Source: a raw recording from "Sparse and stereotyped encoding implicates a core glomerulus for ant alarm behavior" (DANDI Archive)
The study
The authors image odour-evoked calcium signals in living ants to ask how alarm pheromones are represented across the glomeruli of the antennal lobe, and how alike this is between individuals. Ants receive an alarm pheromone, a general odorant or paraffin oil for 5 s.

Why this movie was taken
It is a negative control, paraffin oil alone, from the bilateral imaging set; one of many recordings, not chosen for what it shows. The ant is a live 91-day-old adult worker expressing GCaMP6s in olfactory sensory neurons (ObirOrco-QF2, 15xQUAS-GCaMP6s; also ie1-DsRed). Brighter means higher calcium in their axons. Both antennal lobes are in view, one above the other; right is anterior. Left panel: fluorescence, dim planes brightened. Right panel: rise over the first two volumes, black (0% or less) to white (+190%); falls are not shown, and movement or depth drift can cause speckle, patches or bright edges. Maximum projection of 8 of 33 planes (35-140 um deep), so depth is lost. Sideways movement was corrected, bleaching was not. 40 volumes, about 1.2 s apart, 0-47.18 s; oil given 2.3-7.3 s. Pixels 0.77 um.

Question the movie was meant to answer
Does fluorescence in either antennal lobe change when paraffin oil alone is given, and if so, where and when?

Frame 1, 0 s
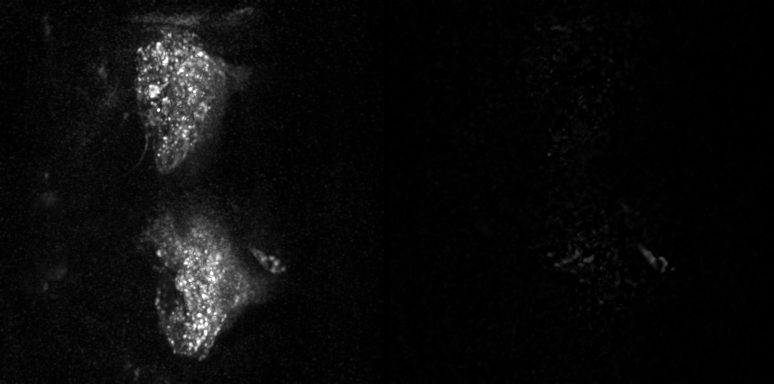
The two antennal lobes, the ant's first olfactory centres, are at rest before any stimulus. Olfactory sensory neurons in each antenna send axons through the antennal nerve into the lobe on their side, where axons carrying the same receptor generally converge on one glomerulus, of which this species has about 500 [PMC11265976]. An odorant opens receptor channels formed with Orco, spikes reach the terminals, and calcium enters to drive transmitter release, so GCaMP6s here reports input from Orco-expressing neurons rather than the output of the lobe.

Both lobes are packed with fine bright puncta, probably axon terminals and varicosities, and one rounded glomerulus in the posterolateral upper lobe rests brighter than its neighbours. This brightness combines resting calcium with indicator level and so does not by itself show activity. Each lobe narrows anteriorly into a dimmer extension, plausibly where axons enter. The rise map is nearly dark, but this is weak evidence of steady calcium, because this volume is half of the two-volume baseline. Weak patches in the lower lobe and in a small separate structure anterior to it, whose identity is unclear, precede the oil, so spontaneous activity or slight movement could explain them.

Paraffin oil now tests whether solvent and delivery alone recruit these neurons; if not, no glomerulus should brighten in time with it.

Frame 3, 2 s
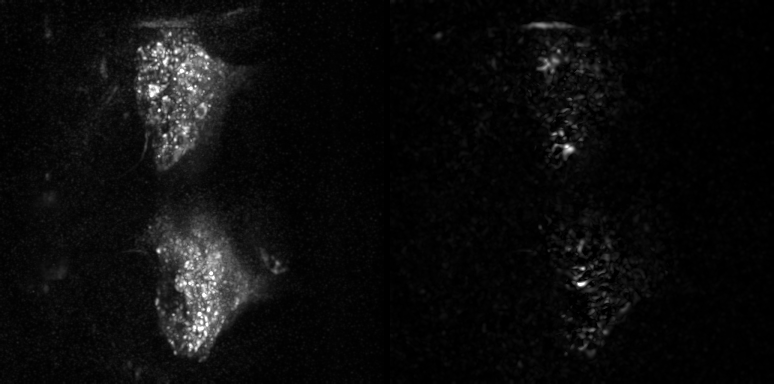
The sensory terminals show no clear response to the oil yet, though patches of apparent rise now appear in both lobes as delivery is just beginning. In the upper lobe, two compact clusters stand out, one toward its lateral end and a brighter one near its medial tip. The lower lobe shows thin crescents and speckle, the brightest crescent bordering its poorly labelled posterior region.

A tissue shift, especially in depth, probably explains much of this: an edge outside the upper lobe brightens at the same time, the small anterior structure has dimmed since the first volume, and the two lobes already lie about 1 µm further apart. The two compact clusters could still be spontaneous calcium entry in a few glomeruli, as sensory neurons can fire without odour. A solvent or airflow response is less likely so early, and would have to persist or grow over the next volumes.

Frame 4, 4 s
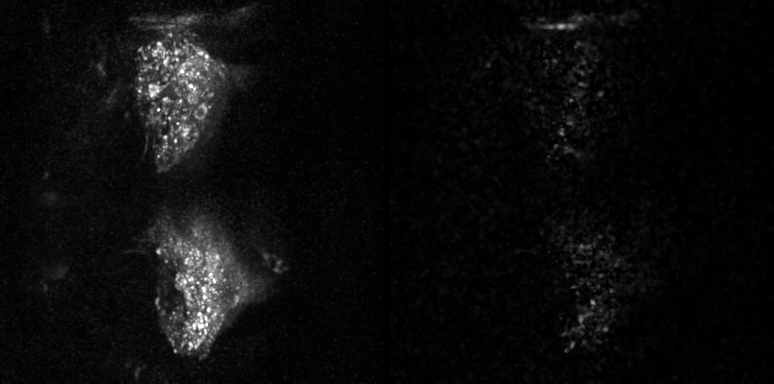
About a second into delivery, the sensory terminals still show no focal response to the oil. The two compact clusters in the upper lobe have faded instead of growing: the lateral one is essentially gone, and only faint remnants mark the one near the medial tip. A sustained solvent or airflow drive should have held or strengthened them, so that reading weakens. Their fading fits either a brief spontaneous calcium rise, with GCaMP6s decaying over a second or so, or tissue moving partly back into place.

What remains is weak, fine speckle scattered through both lobes, with no discrete glomerulus-sized patch standing out. Movement probably accounts for much of it, because the edge outside the upper lobe still brightens, now along a longer stretch, while the clusters fade. A weak, widespread input to both lobes cannot be excluded, but it would need to build while the oil continues and subside afterwards.

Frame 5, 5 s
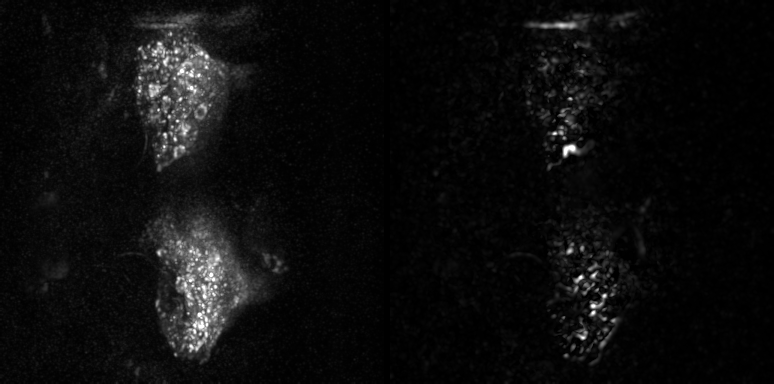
The ant's brain probably shifted within the head during this second, so these rises cannot be read simply as olfactory input. The lower lobe fills with crescents and short curved streaks, its anterolateral margin brightens as a thin rim, and faint fibre-like or edge-like structures outside it brighten too. Displaced glomerular borders would produce this pattern, whereas a few activated receptor types should fill discrete glomeruli. In live ants, muscle contraction or pumping of haemolymph could move the brain this way.

The strongest rise returns near the medial tip of the upper lobe, about where a cluster appeared at 2 s. It runs into a dimmer tail and a thin line along the lobe's border, which favours edge movement. Calcium entry into one or two glomeruli there remains possible, because the oil is still flowing, but the rise began around oil onset, faded, then returned, unlike a steady solvent drive. If it outlasts the disturbance elsewhere, an olfactory origin becomes more plausible.

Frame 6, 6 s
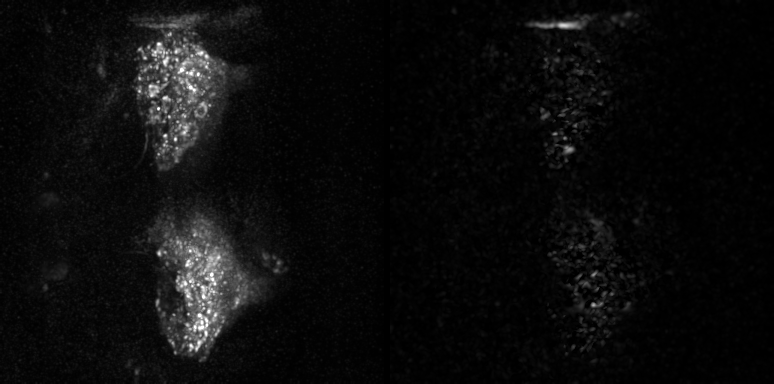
The brain has probably settled only partly, and the sensory terminals still show no clear olfactory response although oil is still flowing. Across the lower lobe the crescents shrink to weak speckle within about a second, while the thin lateral rim fades and the faint structures outside the lobe weaken. Tissue returning in depth explains this joint loss better than adaptation of the sensory neurons, which would not dim non-glomerular edges too. The lobes nevertheless remain about 2 µm further apart than at the start, and the edge outside the upper lobe stays bright.

Near the medial tip of the upper lobe, the strong rise has shrunk to a smaller, dimmer spot. A compact spot in the lateral half of the lower lobe also survives from 5 s at lower strength. Brief calcium entry in one glomerulus remains possible at either site, but both weaken during delivery. A faint, diffuse anteromedial patch in the lower lobe is too weak to call a response.

The rise map cannot show falls, yet one has begun: the bright posterolateral glomerulus of the upper lobe has lost roughly 15% relative to its lobe. Falling calcium, faster bleaching or tissue leaving the imaged depths could cause this.

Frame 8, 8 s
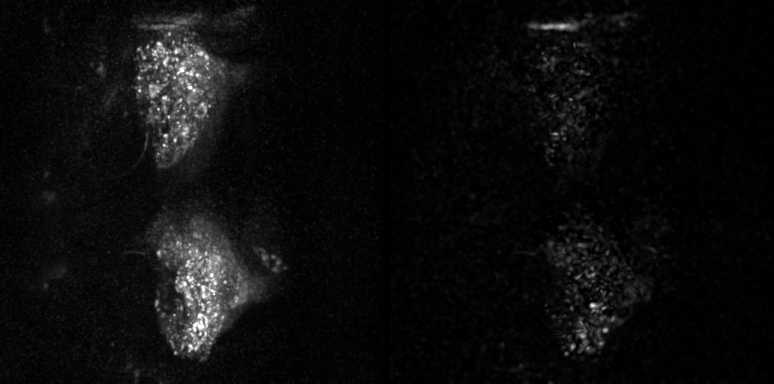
The oil has just stopped, and the sensory terminals show no response that clearly follows it. Speckle builds instead through the lower lobe, strongest in its lateral part, while the upper lobe stays weak. Another shift of the brain, probably in depth, explains most of this: a thin fibre posterior to the lower lobe brightens along with the terminals, and the anterior extension gains a diffuse rise with edge-like streaks at its border. Such a shift could affect the two lobes unequally if the brain tilts.

The best candidate for real calcium entry is a compact spot in the lateral half of the lower lobe. It was faint at 4 s, strong at 5 s, weaker at 6 s and bright again through 7 and 8 s, always in the same place, so its timing fits the oil. It could be one small glomerulus or part of one, but its strongest volumes are also those with movement. It needs to decay on its own to be convincing.

In the upper lobe, the spot near the medial tip was gone by 7 s, and the lower lobe's anteromedial patch faded too, so neither was a sustained oil response. The posterolateral glomerulus keeps dimming, now by about a fifth relative to its lobe.

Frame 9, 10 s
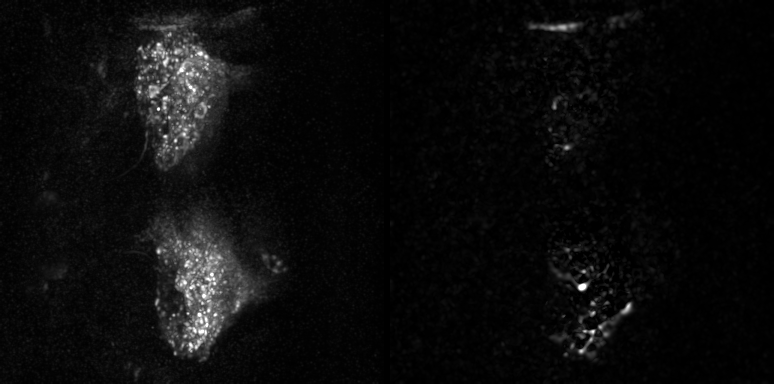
The brain has probably shifted again, about two to three seconds after the oil stopped, so the sensory terminals still show no clear solvent response. The anterolateral rim of the lower lobe brightens, as its lateral rim did at 5 s, and a weaker spot returns near the medial tip of the upper lobe. This repeated pairing suggests tissue moving back to a similar displaced position. Meanwhile the lower lobe's fine speckle thins, and the rises in its anterior extension and posterior fibre fade.

The candidate spot noted at 8 s has roughly halved, so it declines soon after the oil. The lower lobe's overall fluorescence, level through delivery, also drops by about 6% in this volume. A weak, diffuse calcium rise ending with the oil would do this, but so would the shift itself.

The strongest rise is a compact spot more medial in the lower lobe. It lies where a crescent appeared at 2 and 5 s, and its tail runs to the posterior border along a poorly labelled part of the lobe. A displaced edge therefore explains it better than calcium entry into one glomerulus. In the posterior half of the upper lobe, a weak new spot also appears.

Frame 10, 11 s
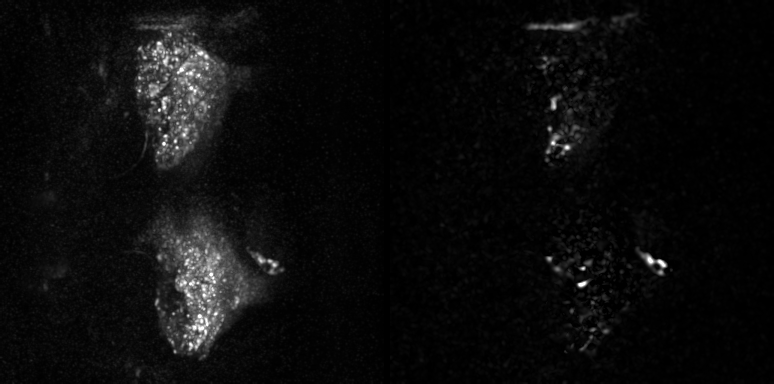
The brain and its surroundings probably keep shifting almost four seconds after the oil stopped, and the sensory terminals show no clear solvent response. The small structure anterior to the lower lobe brightens sharply and appears longer, with a tail reaching back towards the lobe. A change in shape fits tissue moving into the imaged depths better than calcium rising in fixed terminals. The anterolateral rim largely fades at the same time, so this is a different displacement from that at 10 s.

The medial spot in the lower lobe outlasts the rim but has narrowed into a streak, and its tail survives as fragments near the posterior border, so a moving edge remains the likelier source. The lateral candidate spot is now nearly gone.

In the upper lobe, the rise near the medial tip strengthens into puncta around a dark centre. These could be terminals bordering a glomerulus, but their recurrence at 2, 5 and 10 s, from oil onset to after its end, argues against solvent drive. A separate spot inside the posterior half of the lobe, weak at 10 s, is now strong. It had no clear counterpart during delivery and needs to persist.

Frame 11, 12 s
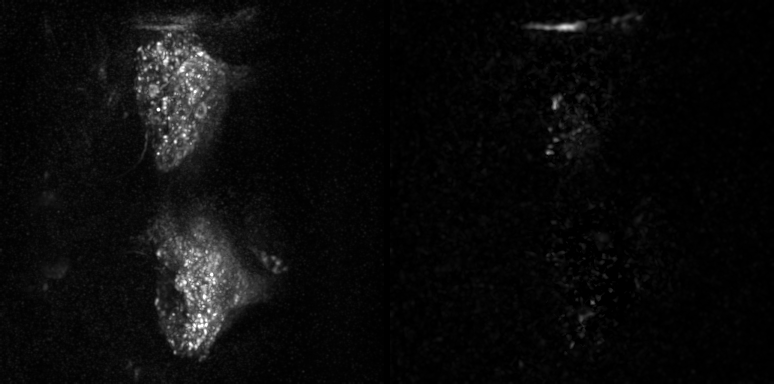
The brain has probably moved back towards its baseline position, about five seconds after the oil stopped, and neither lobe shows a clear solvent response. In the lower lobe, the medial spot and the fragments near the posterior border vanish in the same volume as the rise in the anterior structure, which also looks shorter again. Their joint loss favours returning tissue, because GCaMP6s decay alone would probably leave some afterglow from so strong a calcium rise.

In the upper lobe, the puncta around the dark centre fade to a few, and a weak, diffuse rise lies just anterior to them. Low-level calcium entry into neighbouring terminals could cause it, but so could residual depth displacement, since the edge outside this lobe stays bright. The spot inside the posterior half of the lobe weakens only slightly, at a little over twice its baseline. Because it holds while the rest settles, it is now the main candidate for delayed or spontaneous input.

The posterolateral glomerulus beside it has dimmed by about 30% relative to its lobe since the start, so this lobe is both gaining and losing signal locally. Slow drift in depth could do both.

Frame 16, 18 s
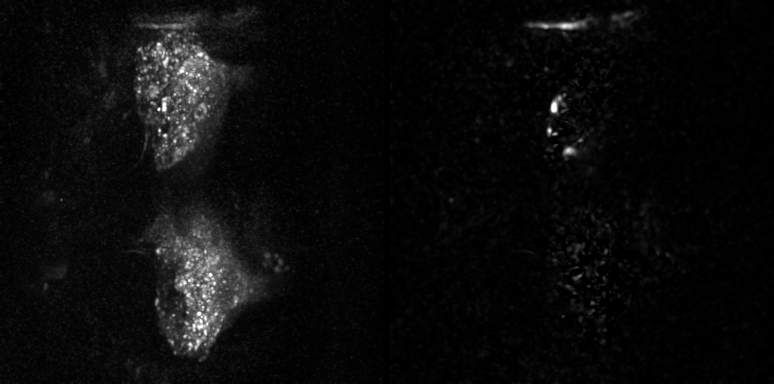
In the upper lobe, one compact site keeps gaining signal well after the oil stopped, while disturbances elsewhere come and go. The posterior spot that emerged at 10 to 11 s persists in place and is stronger by 16 to 18 s, also visibly brighter in fluorescence. It lies about 20 µm inside the lobe, so a moving lobe border cannot easily explain it.

Spontaneous firing in one receptor type could sustain such a rise, but slow depth drift is the likelier cause. In two pheromone recordings from this ant, a similarly bright, elongated spot sits at this place from the first volume, so a standing bright structure may simply be entering the imaged depths. Nearby, the posterolateral glomerulus has meanwhile lost about a third of its signal relative to the lobe. A solvent response is less likely, because the spot has no counterpart in the lower lobe and grows after delivery.

The rise nearer the medial tip fades at 17 s, then returns as a compact spot at 18 s, so it needs to persist. The lower lobe shows only changing speckle, probably movement.

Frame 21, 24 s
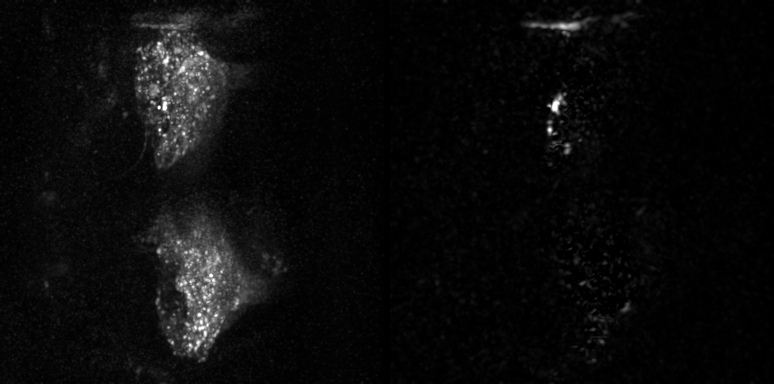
The sensory terminals at one site in the upper lobe keep their raised signal some 17 s after the oil stopped. The compact posterior spot stays bright in every volume from 18 to 24 s, barely altered when the lower lobe is disturbed at 23 s, so brief movement cannot explain it. Sustained spontaneous input to one glomerulus remains possible, but a slow change of depth in this lobe, bringing a standing bright structure into view, fits at least as well. A weaker neighbour in the same arc flickers but remains, which fits either reading.

The spot nearer the medial tip fails its persistence test: it nearly vanishes at 19 s, returns weakly at 21 s, then strengthens as small puncta at 23 s. Movement probably contributes, because at both 18 and 23 s a faint fibre posterior to the lower lobe also brightens.

The lower lobe's sharp flecks at 23 s include the medial spot seen at 2, 5, 10 and 11 s, and they largely disappear within one volume, leaving only a weak patch at its anterolateral margin. The brain probably shifted briefly into a position it had visited before.

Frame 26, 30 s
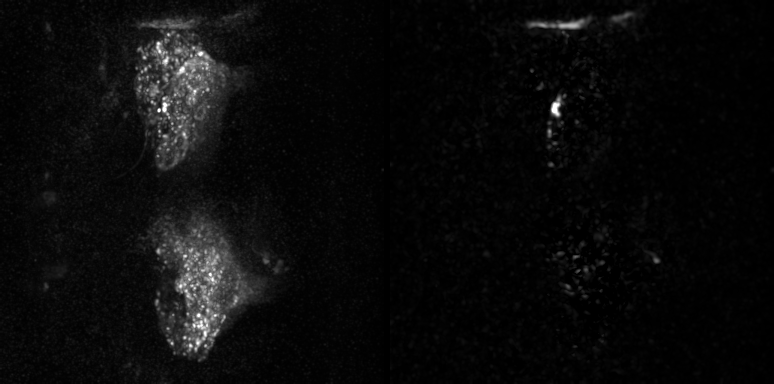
The sensory terminals at the posterior site in the upper lobe still hold their raised signal, now about 23 s after the oil stopped. At 29 s the edge outside the lobe dims sharply and recovers by 30 s, yet this spot barely changes, so the edge is a poor guide to what moves inside the lobe. Sustained spontaneous input to one glomerulus is still possible, but the lobe's fine pattern has slowly become less like its starting pattern, which favours local depth drift. A rise at the top of the map's range could also hide small changes. Its weaker neighbour stays bright through 29 s, then fades.

Near the medial tip, a spot with a diffuse anterior haze appears at 27 s, gains a line along the lobe border at 28 s, and is nearly gone by 30 s. A brief calcium rise in a few terminals could last this long, but crescents in the lower lobe over the same seconds make brain movement more likely. The lower lobe's sharp fleck at 29 s lasts one volume and falls on the medial site that flared in earlier disturbances, so neither lobe shows a delayed solvent response.

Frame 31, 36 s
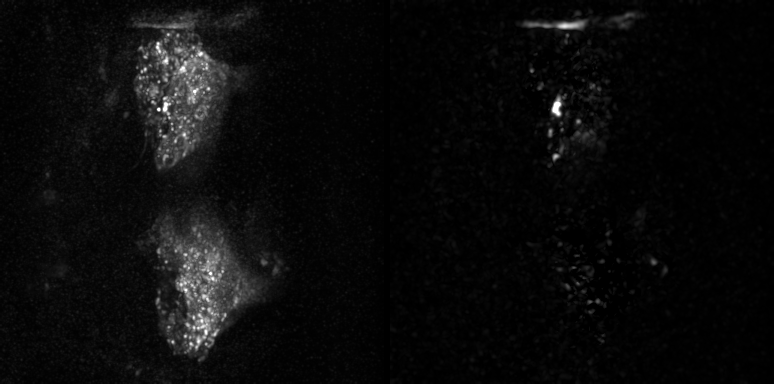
The sensory terminals at the posterior site in the upper lobe still hold their raised signal, nearly 29 s after the oil stopped. The weaker neighbour in the same arc strengthens to a peak at 34 s and fades over the next two volumes, while the main spot barely changes. Because that peak falls in the volume when the lower lobe is disturbed, slight local tilt or depth movement is the likelier cause, although a separate bout of spontaneous input is possible.

A weak, diffuse rise anterior to the arc is present by 33 s and clearer at 36 s, resembling the haze at 12 and 27 s. Low-level calcium entry across several neighbouring glomeruli is possible, but its smoothness and return also fit terminals moving into the imaged depths.

The lower lobe's anterolateral rim and flecks flare at 34 s and largely vanish by 35 s, so the brain probably shifted briefly again. Puncta near the upper lobe's medial tip change in the same volume. Neither lobe shows a delayed solvent response.

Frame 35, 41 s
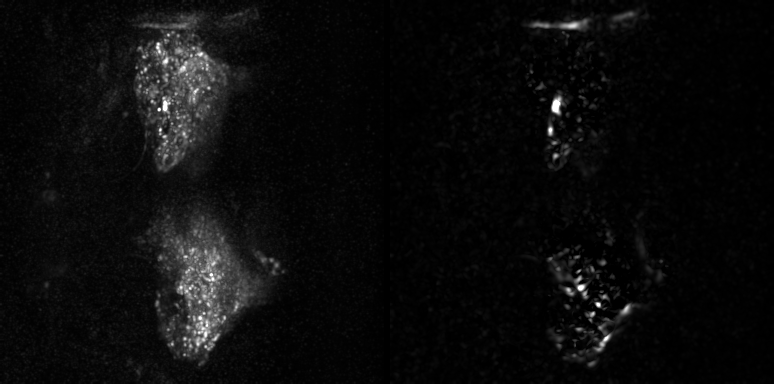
The brain probably rocks twice within the head over these seconds, so the lower lobe's flares do not look like olfactory input. Flecks and part of the anterolateral rim brighten at 39 s, nearly vanish at 40 s, then return more strongly at 41 s, with several flecks at almost the same sites. Sensory terminals loaded with calcium would probably leave GCaMP6s afterglow at 40 s, whereas tissue revisiting one displaced position would switch this sharply. The small anterior structure also lengthens at 41 s, and puncta ring the upper lobe's medial tip in both disturbed volumes.

The posterior site in the upper lobe still holds its raised signal some 34 s after the oil stopped, through both swings, so sustained spontaneous input or slow local drift remain the options. Its weaker neighbour brightens at 41 s with the larger swing, which favours movement there. The anterior haze fades by 40 s and returns only weakly, giving little support for sustained input. Neither lobe shows a delayed solvent response.

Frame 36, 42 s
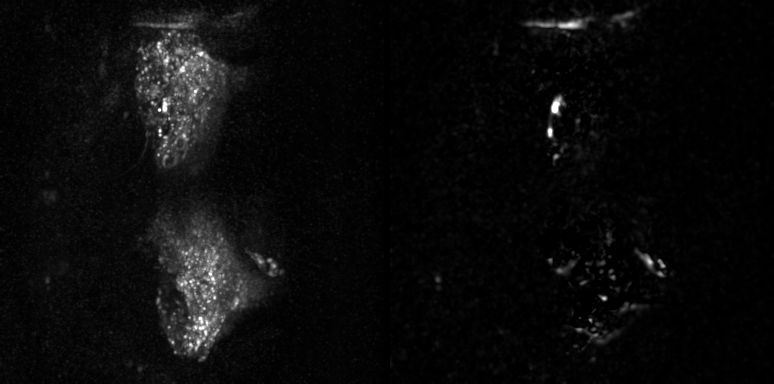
The brain probably swings out of the 41 s position into a different one, rather than returning to baseline, and the sensory terminals still show no delayed solvent response. In the lower lobe, most flecks and the anterolateral rim fade sharply within one volume. Meanwhile the small anterior structure brightens into an elongated band with beads beside it, much as at 11 s, and a crescent appears at the lobe's posteromedial border. The poorly labelled posterior part of the lobe also looks larger and darker in fluorescence. Simultaneous gains, losses and changes of outline fit a new depth or tilt better than calcium rising in fixed terminals, though activity in the anterior structure cannot be excluded.

In the upper lobe, the posterior site holds its raised signal and the medial-tip ring shrinks to a small spot. The weaker neighbour stays bright after the 41 s swing subsides, so that swing is weaker evidence for movement there than I suggested; spontaneous input remains possible.

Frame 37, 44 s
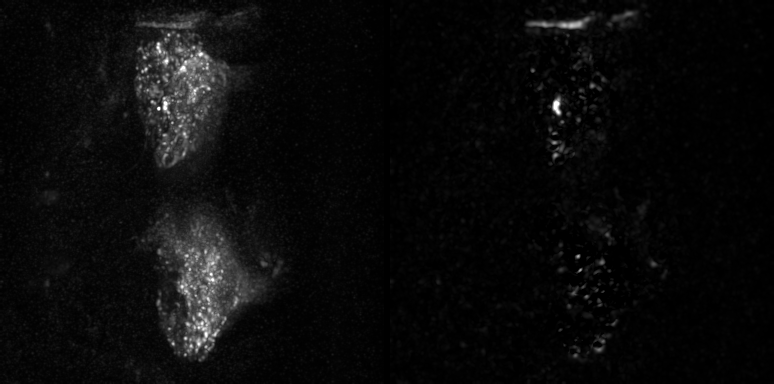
The brain probably swings out of the 42 s position, some 36 s after the oil stopped, and the sensory terminals still show no delayed solvent response. In the lower lobe, the posteromedial crescent disappears and the elongated anterior structure fades to a faint patch, while its poorly labelled posterior part looks smaller again in fluorescence. Fine flecks and small rings replace them, and similar speckle spreads through the upper lobe. Slightly misaligned varicosities would produce such texture across both lobes, whereas odour input should fill discrete glomeruli.

In the upper lobe, the posterior site stays bright but narrows to a crescent, and its weaker neighbour nearly vanishes in the same volume. That shared timing favours movement for the neighbour, so its persistence at 42 s counts less for spontaneous input than I suggested. The main site may still receive sustained input, but its change of shape shows that it is not immune to displacement.

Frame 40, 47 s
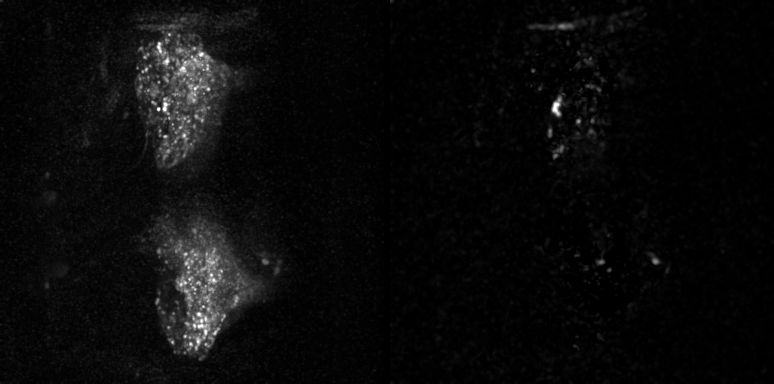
The recording ends with the sensory terminals showing no clear solvent response in either lobe, some 40 s after the oil stopped. The lower lobe's flecks thin over three volumes to a few weak spots, so its tissue probably settles nearer its baseline position. One small spot in its anteromedial half holds its place throughout, but it is too weak to separate local calcium entry from residual displacement. The small anterior structure dims at 45 s and then brightens again, so settling is incomplete.

In the upper lobe, the posterior site stays bright, while its lateral tail and weaker neighbour appear together at 45 and 47 s and recede at 46 s. This shared flicker favours small movements at the site's margins. Unlike the lower lobe, the upper lobe as a whole has not returned to its starting pattern: the posterolateral glomerulus ends more than 40% dimmer relative to its lobe. Slow local drift therefore remains the likelier cause of the bright site, with sustained spontaneous input unproven. The site's growth after delivery, on one side only, does not suggest that oil recruited these neurons, although brief or weak responses could be hidden by movement.

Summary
Olfactory sensory neurons carry odour signals from each antenna to the antennal lobe, where axons sharing a receptor generally converge on one glomerulus. Calcium entering their terminals drives transmitter release, and GCaMP6s reports that input.

In this ant, neither lobe developed a clear pattern of active glomeruli that followed the oil (2.3-7.3 s). Brief rises at 5 s, during delivery, and around 10-11, 23, 34 and 39-44 s came with brightening lobe rims, outside structures or changes of outline. The brain probably moved each time; the lobes spread up to about 2.4 µm further apart.

Two slower changes ran through the upper lobe. A compact site in its posterior half appeared at 10-11 s, grew to about 20 s and remained bright to 47 s. A bright posterolateral glomerulus meanwhile dimmed, by about a fifth at 8 s and more than 40% at 47 s relative to its lobe. Slow depth drift could produce both.

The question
Paraffin oil evoked no convincing response, although fluorescence did change. The rises at 5 s had largely collapsed by 6 s while oil still flowed. One small spot in the lateral lower lobe followed the oil's timing (4-10 s), but reappeared with movement at 23, 39 and 41 s. The lower lobe's overall fluorescence stayed level to 8 s, then fell 6% by 10 s, which could mark a weak diffuse rise or a shift. The lasting posterior rise began after delivery, without a lower-lobe counterpart. In two pheromone recordings from this ant, by contrast, several larger patches across the two lobes stayed raised through delivery.

The movie answers the question partly. It argues against a strong, sustained solvent response, but movement, a two-volume baseline, uncorrected bleaching, hidden falls and the use of 8 of 33 planes could conceal weak, brief or inhibitory ones. One trial in one ant cannot settle it.

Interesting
1. The posterior upper-lobe site stays bright from about 16 to 47 s. In both pheromone recordings a similar spot is bright there from the start, so drift into view is more likely than a bout of spontaneous firing. Confidence is moderate. Three-dimensional registration and a calcium-insensitive marker in the same axons would test it.

2. The posterolateral glomerulus also fades in both pheromone recordings, from about the same moment, so the fall is not specific to oil. Switching of the air stream, faster bleaching, or drift repeated in each recording could cause it. Confidence is high in the fall, low on its cause. Recordings without any valve switch would separate these.

3. The brain seems to revisit displaced positions: the lower lobe's rim flares at 5, 10, 23-24, 34, 39 and 41 s, and one medial spot at 2, 5, 10-11, 23, 29 and 41 s. Muscle contraction or haemolymph pumping could drive this; the cause is unknown. Filming the antennae and mouthparts would show whether they coincide.

4. The posterior part of the lower lobe contains a poorly labelled region. It might be a gap between dorsal and ventral parts of the lobe, a landmark described in this ant [PMC11265976], or hold glomeruli lacking Orco-expressing input; in another ant about 20% of glomeruli remain without Orco [PMC11160473]. Confidence is low. Synapsin and Orco staining would distinguish these.

